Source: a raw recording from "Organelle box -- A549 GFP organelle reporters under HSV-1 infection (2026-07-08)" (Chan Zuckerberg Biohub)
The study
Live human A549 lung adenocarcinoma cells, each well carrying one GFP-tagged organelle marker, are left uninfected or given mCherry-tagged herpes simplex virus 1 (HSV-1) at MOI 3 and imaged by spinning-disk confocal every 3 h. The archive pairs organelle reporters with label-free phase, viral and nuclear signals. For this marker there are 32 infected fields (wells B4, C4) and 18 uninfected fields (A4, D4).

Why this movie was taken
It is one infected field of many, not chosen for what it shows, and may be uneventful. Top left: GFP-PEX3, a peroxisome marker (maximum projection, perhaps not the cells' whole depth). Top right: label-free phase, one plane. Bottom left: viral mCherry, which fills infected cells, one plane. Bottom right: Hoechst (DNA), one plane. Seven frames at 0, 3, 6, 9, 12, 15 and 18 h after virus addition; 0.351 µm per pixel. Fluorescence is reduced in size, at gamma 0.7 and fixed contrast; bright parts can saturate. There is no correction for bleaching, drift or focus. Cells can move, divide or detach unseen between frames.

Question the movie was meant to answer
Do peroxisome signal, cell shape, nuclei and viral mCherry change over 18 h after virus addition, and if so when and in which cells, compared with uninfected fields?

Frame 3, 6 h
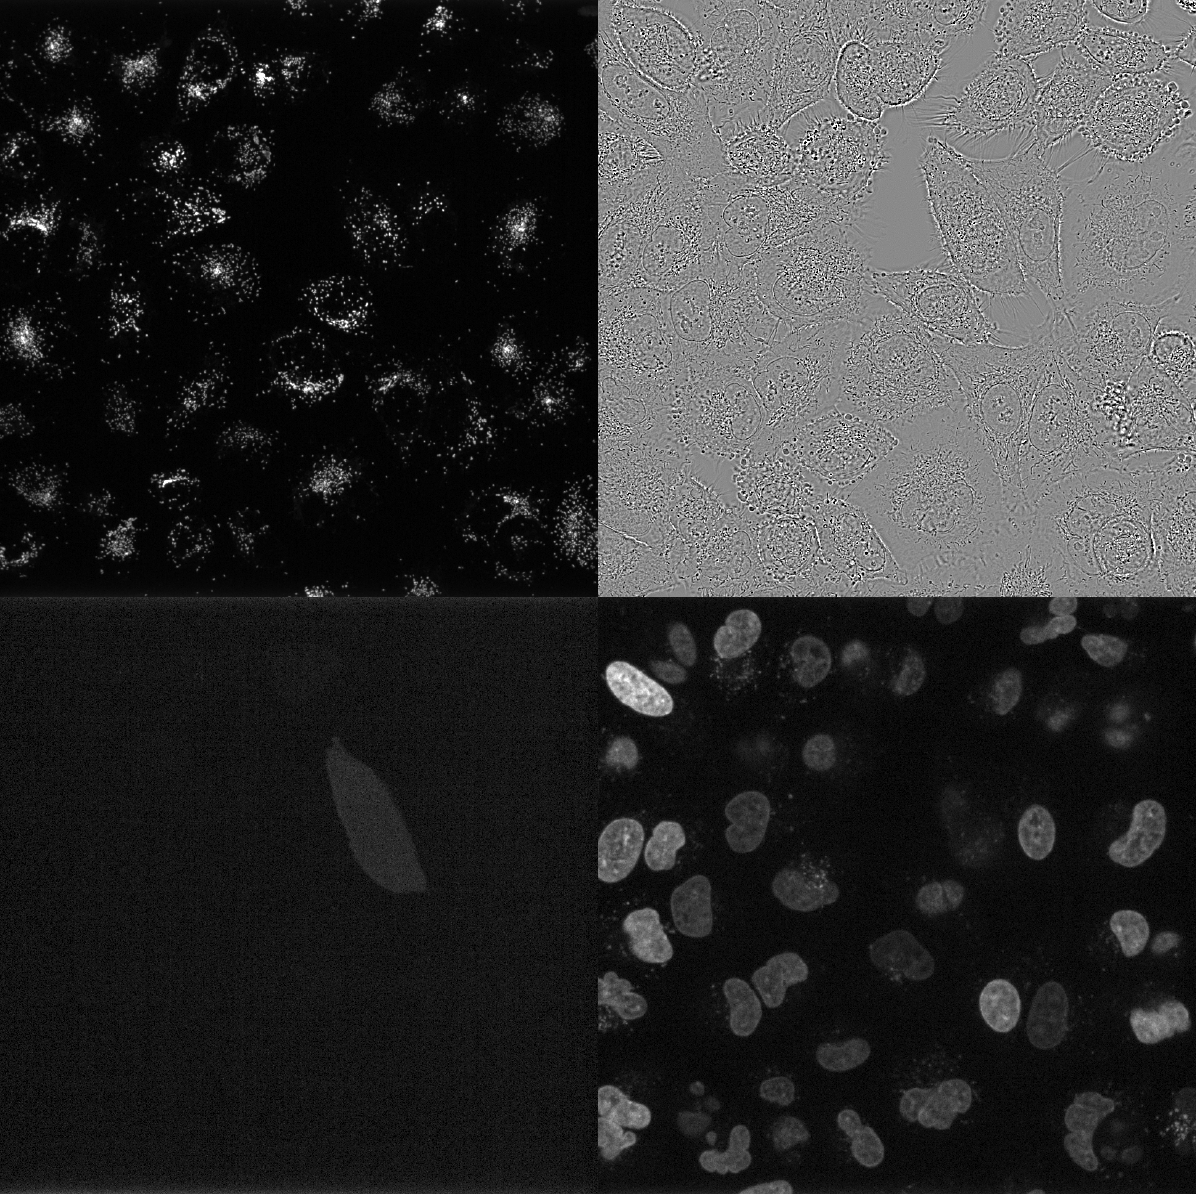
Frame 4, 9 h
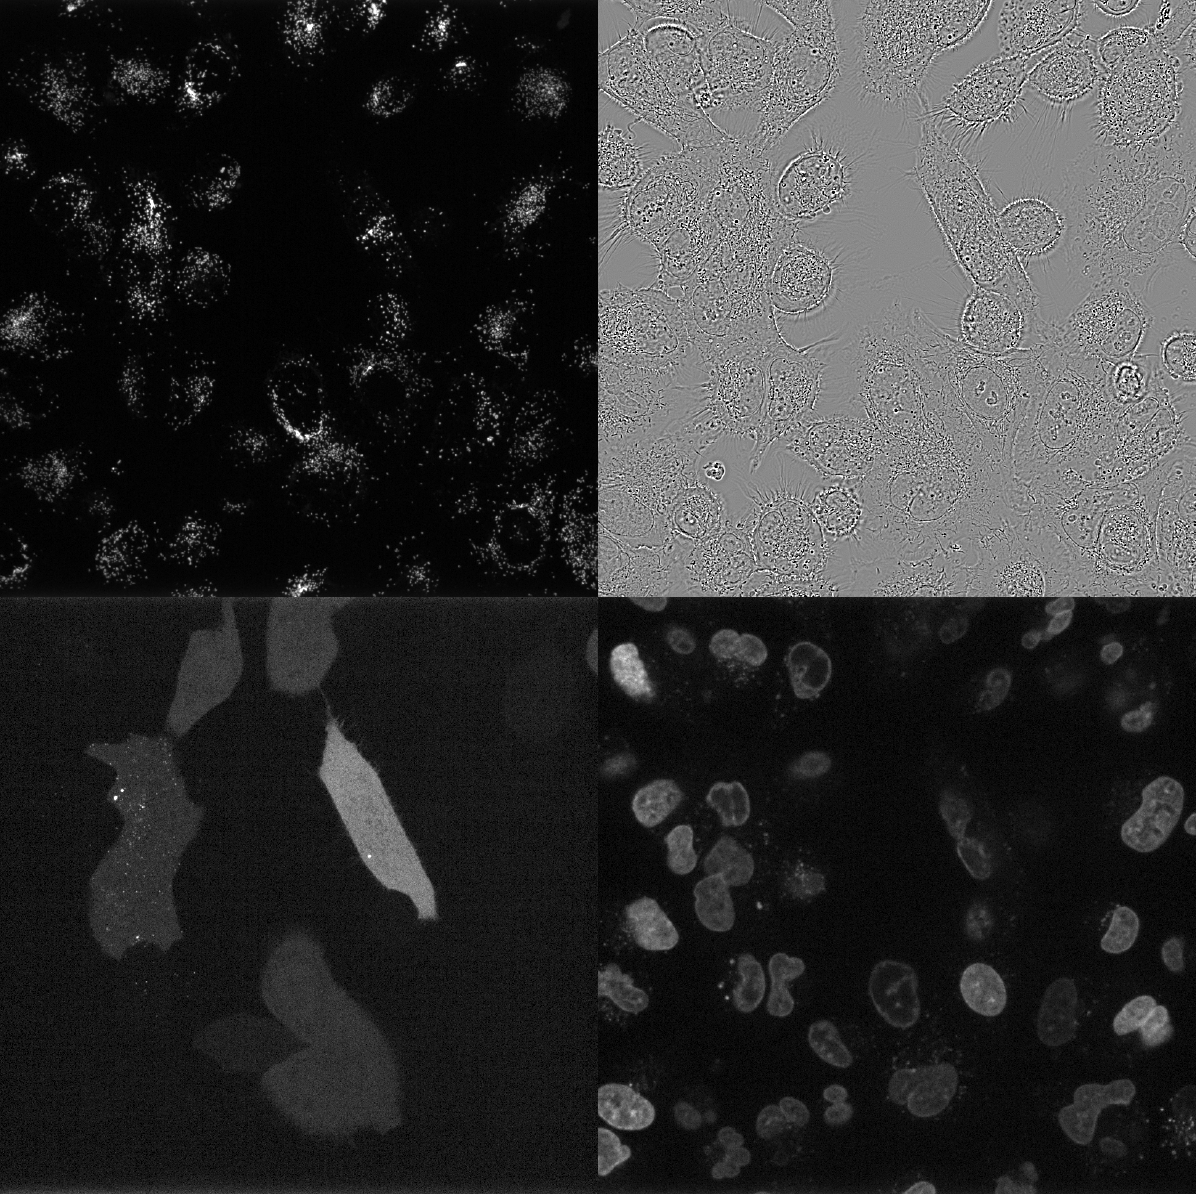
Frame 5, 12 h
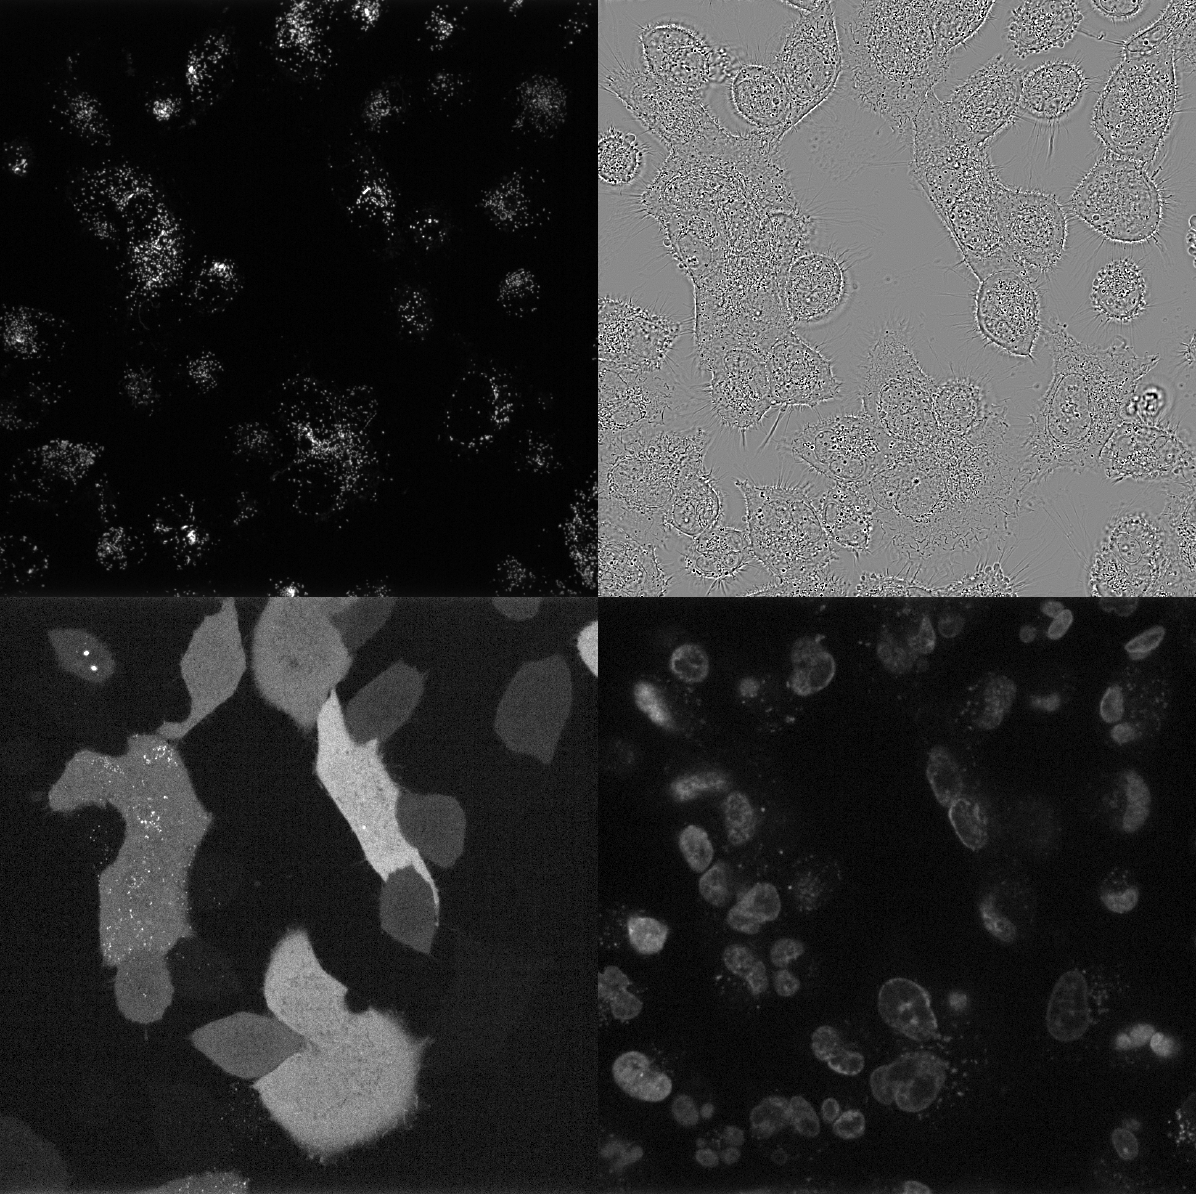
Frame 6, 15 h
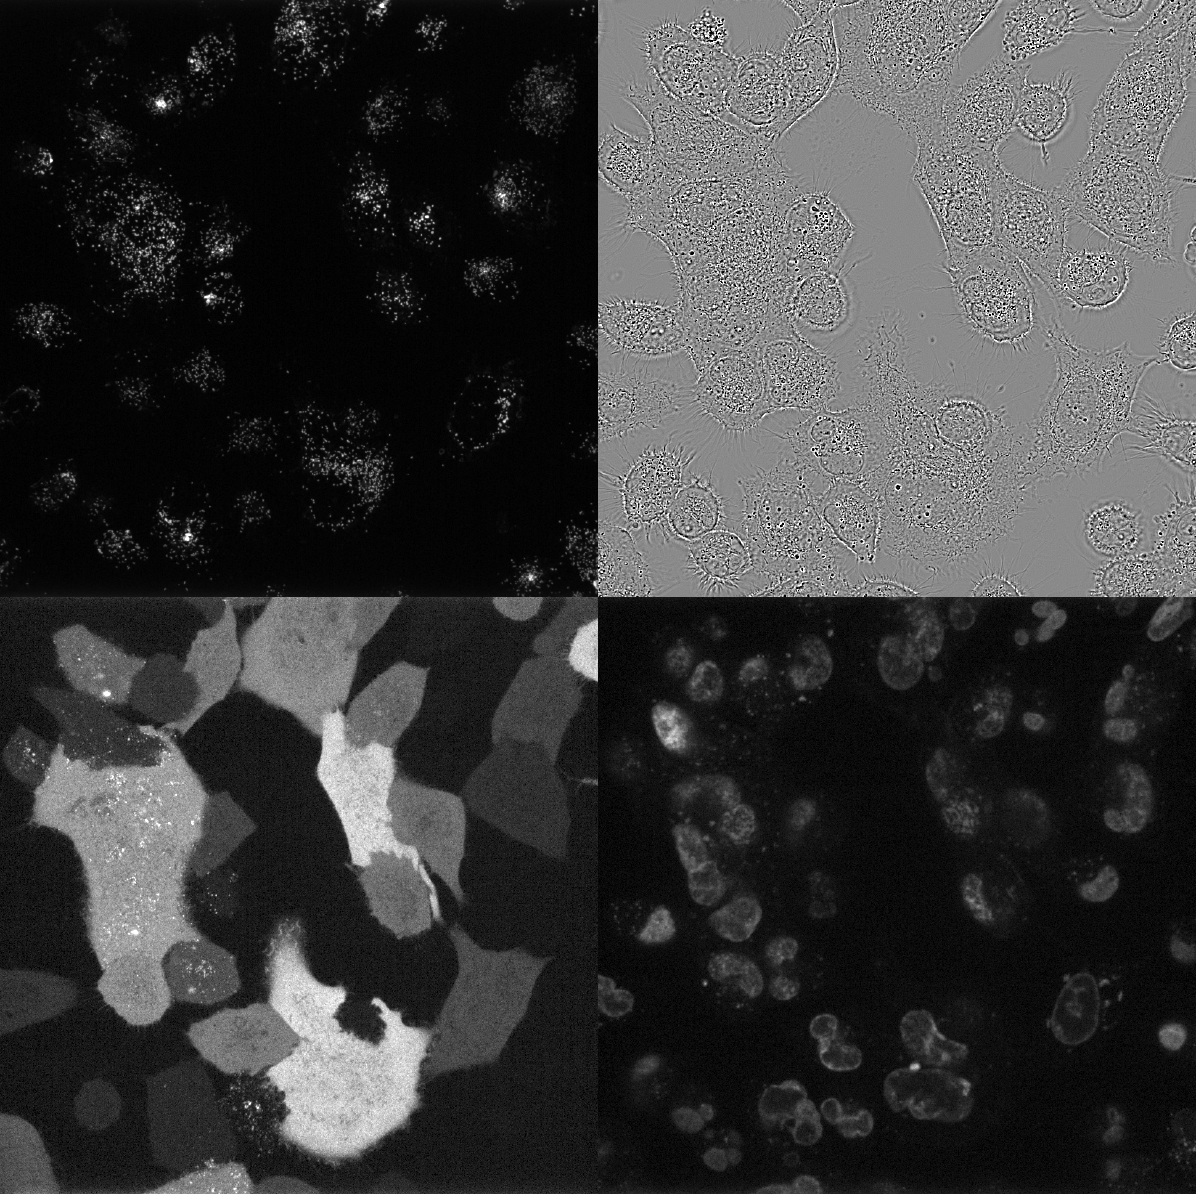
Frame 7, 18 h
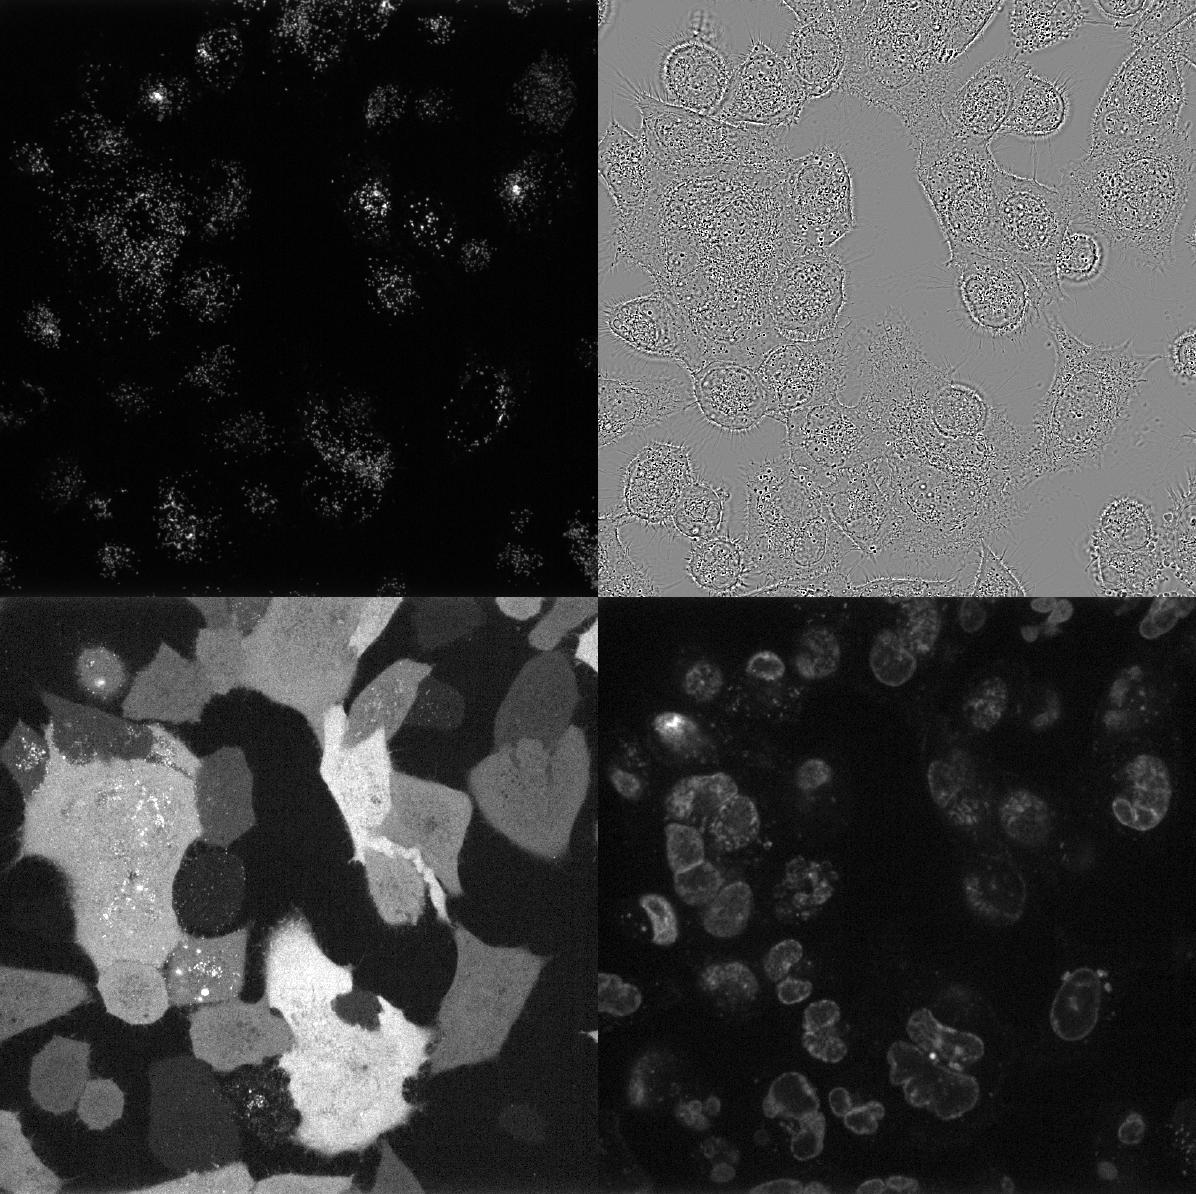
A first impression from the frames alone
MCherry-silent neighbours of the left syncytium carry bright viral-reporter puncta without diffuse mCherry. Seen: at 9 h small mCherry puncta lie just below the left mass where no diffuse signal is visible. At 12 h similar puncta sit in a dark area filling its notch. By 18 h a near-background rounded cell on its gap side carries puncta, mostly near its edge. Most such puncta hug this mass; a smaller case lies beside the lower mass. Inference: the syncytium may pass particulate mCherry (vesicles, debris, nibbled cytoplasm) to neighbours before or without productive expression. The notch is mostly bright by 15 h, so at least one neighbour may later have fused or been covered, while the gap-side cell stays near background. Thin syncytial processes overlying these cells, or autofluorescent bodies, are alternatives.

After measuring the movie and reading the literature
Red specks in faintly lit neighbours of infected cells
Small red specks of the viral reporter are real and absent from uninfected wells, but four of the five "silent" neighbours that carried them were already glowing faintly, so the specks may be those cells' own reporter; passage from the fused mass was never seen, though specks late on favour cells touching bright ones.

Which tests are missing comes first. Deciding whether these specks were made by the cell or received from a neighbour needs recipients that cannot express the reporter, membrane and lysosome markers, mCherry z-stacks and minute-scale imaging. None exists here, so the cause is untested.

What is seen: small mCherry specks beside the left multinucleate mass are real. They exceed noise, do not follow peroxisomes, and the detector finds only 0-6 spots per frame in two uninfected fields. But 4 of the 5 named cells are not silent. Against same-sized dark patches and against predicted glow from bright neighbours, the notch, gap-side, lower and left-below cells all have their own faint diffuse signal. Only 1 of 5, the right-hand cell below the mass at 9 h, has specks with no measurable diffuse signal (z=0.0); it is dimly lit at 12 h and bright by 15 h. Searching every frame for speck clusters without diffuse signal finds none in three other infected fields, although faintly lit specked cells occur in all three. Gamma and fixed contrast make faint cells look dark, which probably made the label "silent".

Two readings remain. Later-starting infected cells may gather some of their own mCherry in compact bodies. In C_4_15, two specked cells touching no bright cell have diffuse signal at 9 h (z=12.9 and 7.7) and are bright at 12 h; the mass itself carries specks; the gap-side cell's specks are not polarised toward it. mCherry is known to persist in lysosomes (PMC3931630).

Alternatively, bright cells pass particulate reporter by contact. At 15-18 h, 17 of 33 dim cells touching a bright cell have specks against 0 of 11 others. I expected this to come from the main movie; it does not, being 10 of 22 against 0 of 8 without it (p=0.029). It is clear at 15 h (p=0.023), not at 18 h alone (p=0.12), and absent at 9-12 h (3 of 12 against 5 of 22). Cells recur between frames and overlying slivers, invisible in a single plane, would give the same bias. Specks also correlate only weakly with diffuse level, which own expression does not predict.

I put own expression at about 55% and receipt at about 30%. The nearest opened paper films HSV-1-encoded eGFP passing through nanotubes (PMC5142513), so transfer as a class is known; what is left here is one silent punctate cell and a late contact association, without a seen transfer. The record reports neither.

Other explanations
1. Received particulate mCherry (vesicles, debris, nibbled cytoplasm), perhaps alongside own expression: about 30%. For: the late contact bias, which persists without the main movie, and one silent punctate cell that later lights up. Against: isolated punctate cells early, no early bias, no polarity, silent clusters in 0 of 3 other infected fields. No transfer event seen.
2. Slivers or processes of bright cells above or below the neighbour: about 10%. Would also give contact bias. Best at the ragged edge by the lower mass; poor for discrete round spots across the gap cell. Untestable with one mCherry plane.
3. Infection-induced autofluorescent bodies: about 4%. Absent in uninfected wells, but those do not control for infection-induced autofluorescence.
4. Bleed-through, noise or hot pixels: about 1%.

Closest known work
Nearest, opened: PMC5142513 (passages). HSV-1 NV1066-encoded eGFP passes from infected to uninfected mesothelioma cells through nanotubes, followed by rising signal in recipients. Same: viral reporter reaching neighbours. Differs: nanotubes, coculture, transfer actually filmed. Left as new here: only punctate reporter in A549 neighbours of a syncytium, with one clearly silent cell and no demonstrated transfer.
PMC5923088 (opened): shed microvesicles carry HSV-1 to other cells and L-particle protein transfer is cited; isolated vesicles, no such live puncta in the passages read.
PMC3931630 (opened): mCherry persists in lysosomes; not viral.
PMC4664988 (opened): mCherry pKa at or below 4.5; fusion aggregates in alphaherpesviruses.
PMC7948757 (opened): gC-mCherry HSV-1 in compartments; a fusion, unlike a cell-filling reporter.
Abstract only: PMC5671993, onset of HSV-1 expression varies by over 3 h; PMC8074074, influenza and trogocytosis; PMC3312246, phagocytosis-like herpesvirus uptake.

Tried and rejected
Bleed-through: rejected for GFP by shift test; Hoechst peaks near zero shift at 9 h on only 8 spots, not at later frames. Noise: near-zero counts in controls and before 9 h. Glow from bright neighbours as the cause of faint diffuse signal: insufficient for the notch, gap-side, lower and left cells. First contact test (29/95 adjacent, 8/85 not) may count bright halos as cells; replaced by stricter time-split tests. My own suspicion that the late contact bias was a main-movie effect failed: it persists without that movie. Polarity of puncta: none, one cell.
Display: GFP alone is a maximum projection; mCherry is one plane, not averaged, so projection cannot create the puncta, but one plane cannot place them inside a cell. Downsizing, gamma 0.7 and fixed contrast make faint diffuse cells look silent, which likely produced the first reader's 'no diffuse' label. Saturation hides puncta in the brightest masses, limiting comparison with donors. This is one excerpted field with 3 h gaps.

